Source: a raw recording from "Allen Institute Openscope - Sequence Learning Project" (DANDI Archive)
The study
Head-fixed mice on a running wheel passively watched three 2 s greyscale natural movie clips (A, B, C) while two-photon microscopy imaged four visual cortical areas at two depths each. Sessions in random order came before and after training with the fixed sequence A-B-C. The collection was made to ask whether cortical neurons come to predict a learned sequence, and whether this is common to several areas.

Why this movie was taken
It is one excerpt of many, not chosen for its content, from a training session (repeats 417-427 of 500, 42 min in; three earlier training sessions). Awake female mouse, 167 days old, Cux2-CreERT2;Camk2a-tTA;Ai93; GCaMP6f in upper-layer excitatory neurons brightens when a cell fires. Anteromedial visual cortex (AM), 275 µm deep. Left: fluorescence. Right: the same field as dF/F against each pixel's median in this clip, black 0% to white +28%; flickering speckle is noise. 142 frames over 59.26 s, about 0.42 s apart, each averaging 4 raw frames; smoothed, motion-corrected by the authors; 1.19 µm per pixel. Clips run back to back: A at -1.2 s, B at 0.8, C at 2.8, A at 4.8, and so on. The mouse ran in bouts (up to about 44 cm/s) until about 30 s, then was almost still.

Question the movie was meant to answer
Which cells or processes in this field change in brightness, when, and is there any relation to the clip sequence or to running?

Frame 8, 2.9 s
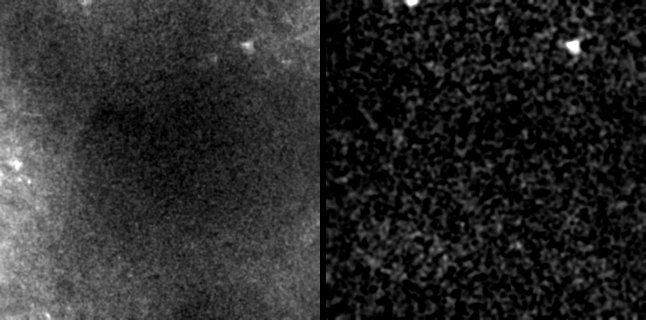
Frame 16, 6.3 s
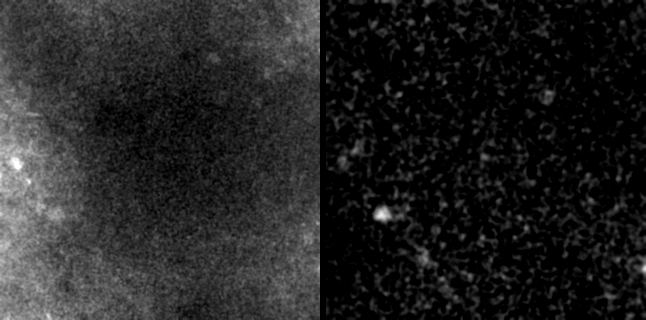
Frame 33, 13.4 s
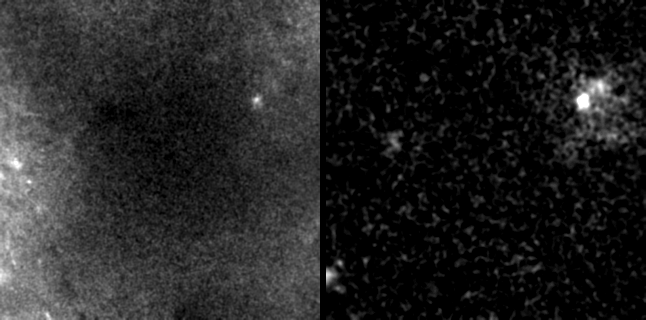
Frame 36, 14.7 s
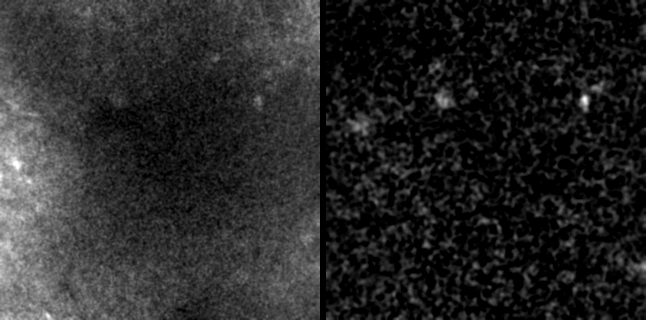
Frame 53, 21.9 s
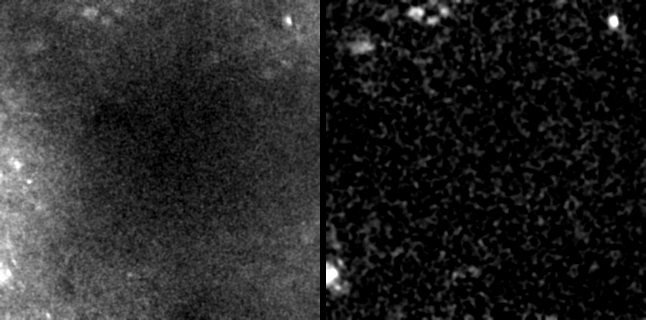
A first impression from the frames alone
A margin source and its branches flash as clip A gives way to B, with a strength that waxes and wanes over the minute. Seen: clear rises at 0.8, 6.7-7.1, 18.9, 24.8, 30.7 and 37.0 s, six of ten A-to-B switches, with the mouse running or still. Branches are sharp at 24.8 and 37.0 s. The rises at 42.9 and 48.8 s are faint and the last switch gives none. At 43.7 s, 0.9 s into B, a spot appears at nearly the same margin site, perhaps the same source firing late. One off-phase rise occurs at 15.1 s. Inference: the timing fits B's first images, the A-to-B change or an expectation signal. The run of strong responses followed by decline suggests slow gain change, waning arousal after running ended, or axial drift.

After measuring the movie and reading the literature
One neuron often fires as clip B replaces A
In a mouse watching three short films in a fixed loop, one nerve cell at the edge of the image lit up clearly at six of ten moments when the second film replaced the first, and branches in the same place did so at three of ten in a recording six days earlier.

First, what is missing. The test that would tell B's images from the A-to-B change or a learned expectation, the same cell on the same day with B after A, B, C and grey, could not be run. The claim is therefore about timing in one cell, not cause.

A nerve cell sliced by the left edge of this AM field, with branches fanning out beside a bright neighbour, flashes as clip A gives way to B. All six events listed by the first reader are in the pixels (seen), so the count is six of ten switches, with weak rises at some of the rest and one off-phase event at 15.1 s. Averaged over switches, source and branches step up at A-to-B and not at B-to-C or C-to-A. Because the cell was picked by eye, I scanned the field blindly: only the two tiles at this source beat the A-to-B null, although a cruder phase test was not exclusive.

In the same mouse and plane six days earlier, with the animal still, a template of the branches rises at three of ten A-to-B switches, p about 0.001-0.002. This fails without those three (p=0.12), and there are off-phase rises at 27.3-27.7 and 33.6 s. The two largest events align at exactly the tissue shift between the recordings, so this is the same arbor. The cell body is outside that image, and the coarse tile test there found nothing.

Could processing have made it? Averaging four frames blurs timing to about 0.4 s, but cannot create phase locking or branches; motion and whole-field brightness changes are too small. A per-pixel baseline from one minute affects amplitudes, not phase. The one-minute excerpt does limit all counts.

The rise falls within the first tenths of a second of B, as an ordinary visual response would. The random-order clip, nine days earlier, shows nothing at 11 B onsets, only two of them after A. At the reliability seen elsewhere, zero of two is unsurprising, and day-to-day gain change would suffice.

Waxing and waning is not established (p=0.07 and 0.12; no trend), and running does not predict strength. Local contrast of the neighbouring soma does correlate with event size (rho 0.79), so slight local depth shift remains possible. The 43.7 s spot lacks the branch pattern.

No source paper was found. The nearest opened paper, PMC8397750, already describes sparse V1 movie responses with precise timing and unstable gain; what is left is one AM example with visible branches.

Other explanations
1) Learned expectation/sequence signal, about 8%. FOR: seen in both fixed-order clips, in neither 2 A-to-B nor 11 B onsets of the random-order clip (A-to-B z -0.3 and 0.1; largest at any B 1.5), where earlier-day-sized events would reach z 3.7-7.2 and strong main ones 8.6-12.3 (weak ones only 2.1-4.8). AGAINST: at 3-6 in 10, zero of 2 is expected by chance (16-49%); first training day; nine days' drift or gain change would also silence the cell. No firing before B within about 0.4 s.
2) Change of image as such rather than B content: inside the 80%, not separable. Not any cut: B-to-C and C-to-A near zero, except one event at 15.1 s.
3) Slow gain or arousal: not shown; strong events at 24.8, 30.7, 37.0 s came at about 0 cm/s. Pupil unavailable.
4) Axial drift behind the late weakness: not excluded. Image correlation and dot contrast steady (426 to 437), but soma contrast falls about 9% and source baseline about 3%, and local soma contrast correlates with event size (rho 0.79 branches, 0.72 source) and source baseline with branches (0.65). The soma's own activity plateau contaminates that measure.
5) Motion or light leak: rejected.
6) Chance from picking one ROI: unlikely.
7) Bright soma as the source: its plateau starts at 23.5 s, before the 24.8 s event; weaker locking, p=0.017.

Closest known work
Nearest, opened (passages): PMC8397750. Mouse V1 layer 2/3 responses to repeated natural movies are sparse episodes, precise in time but unstable in gain across weeks. Same: brief time-locked episode, recurring across days with varying strength. Differs: V1, one continuous movie, somata. What is left as new: only the instance, in AM, with visible branches, at a clip boundary of a trained loop.
PMC8397766 (passages opened): V1 natural-movie responses gain and lose individual peaks over weeks; could explain silence nine days earlier. Differs: V1, no clip order.
PMC10849505 (passages opened): V1 layer 2/3, trained grating sequence; more cells active near element onset or just before the next transition after training; omission but no substitution error. Same: trained order, onset-locked activity. Differs: gratings, V1, populations, order controls.
PMC6974354 (abstract only): V1 layer 5 soma and dendrite calcium highly coupled. Differs: layer 5 apical dendrites.
PMC10192216 (abstract only): OpenScope soma/apical dendrite dataset over days; different stimuli and aim.

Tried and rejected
14-bin phase-peak test over tiles: not exclusive to this source. Tile test in rec_16015128: no A-to-B tile above the null, and one B-to-C tile was; only the branch template finds the recurrence, and the source itself lies about 5 px outside that image. Template from the 15.1 s event: p=0.068 and 0.096. Recurrence without its three best switches: p=0.12. Random-order clip: no event at any B onset above z 1.5; registered source box maximum z 2.7 at 10.93 s, on grey. First motion script failed on a library argument, rerun in a check. Wax-and-wane and running links not established. In the other-mouse movies, tiles lock to B-to-C, C-to-A and A-to-B switches, so switch-locked cells are not special to this field. Field-wide event onsets in the main movie show no strong crowding at B onset: 23, 12, 19, 12, 18, 20 per second of the cycle.

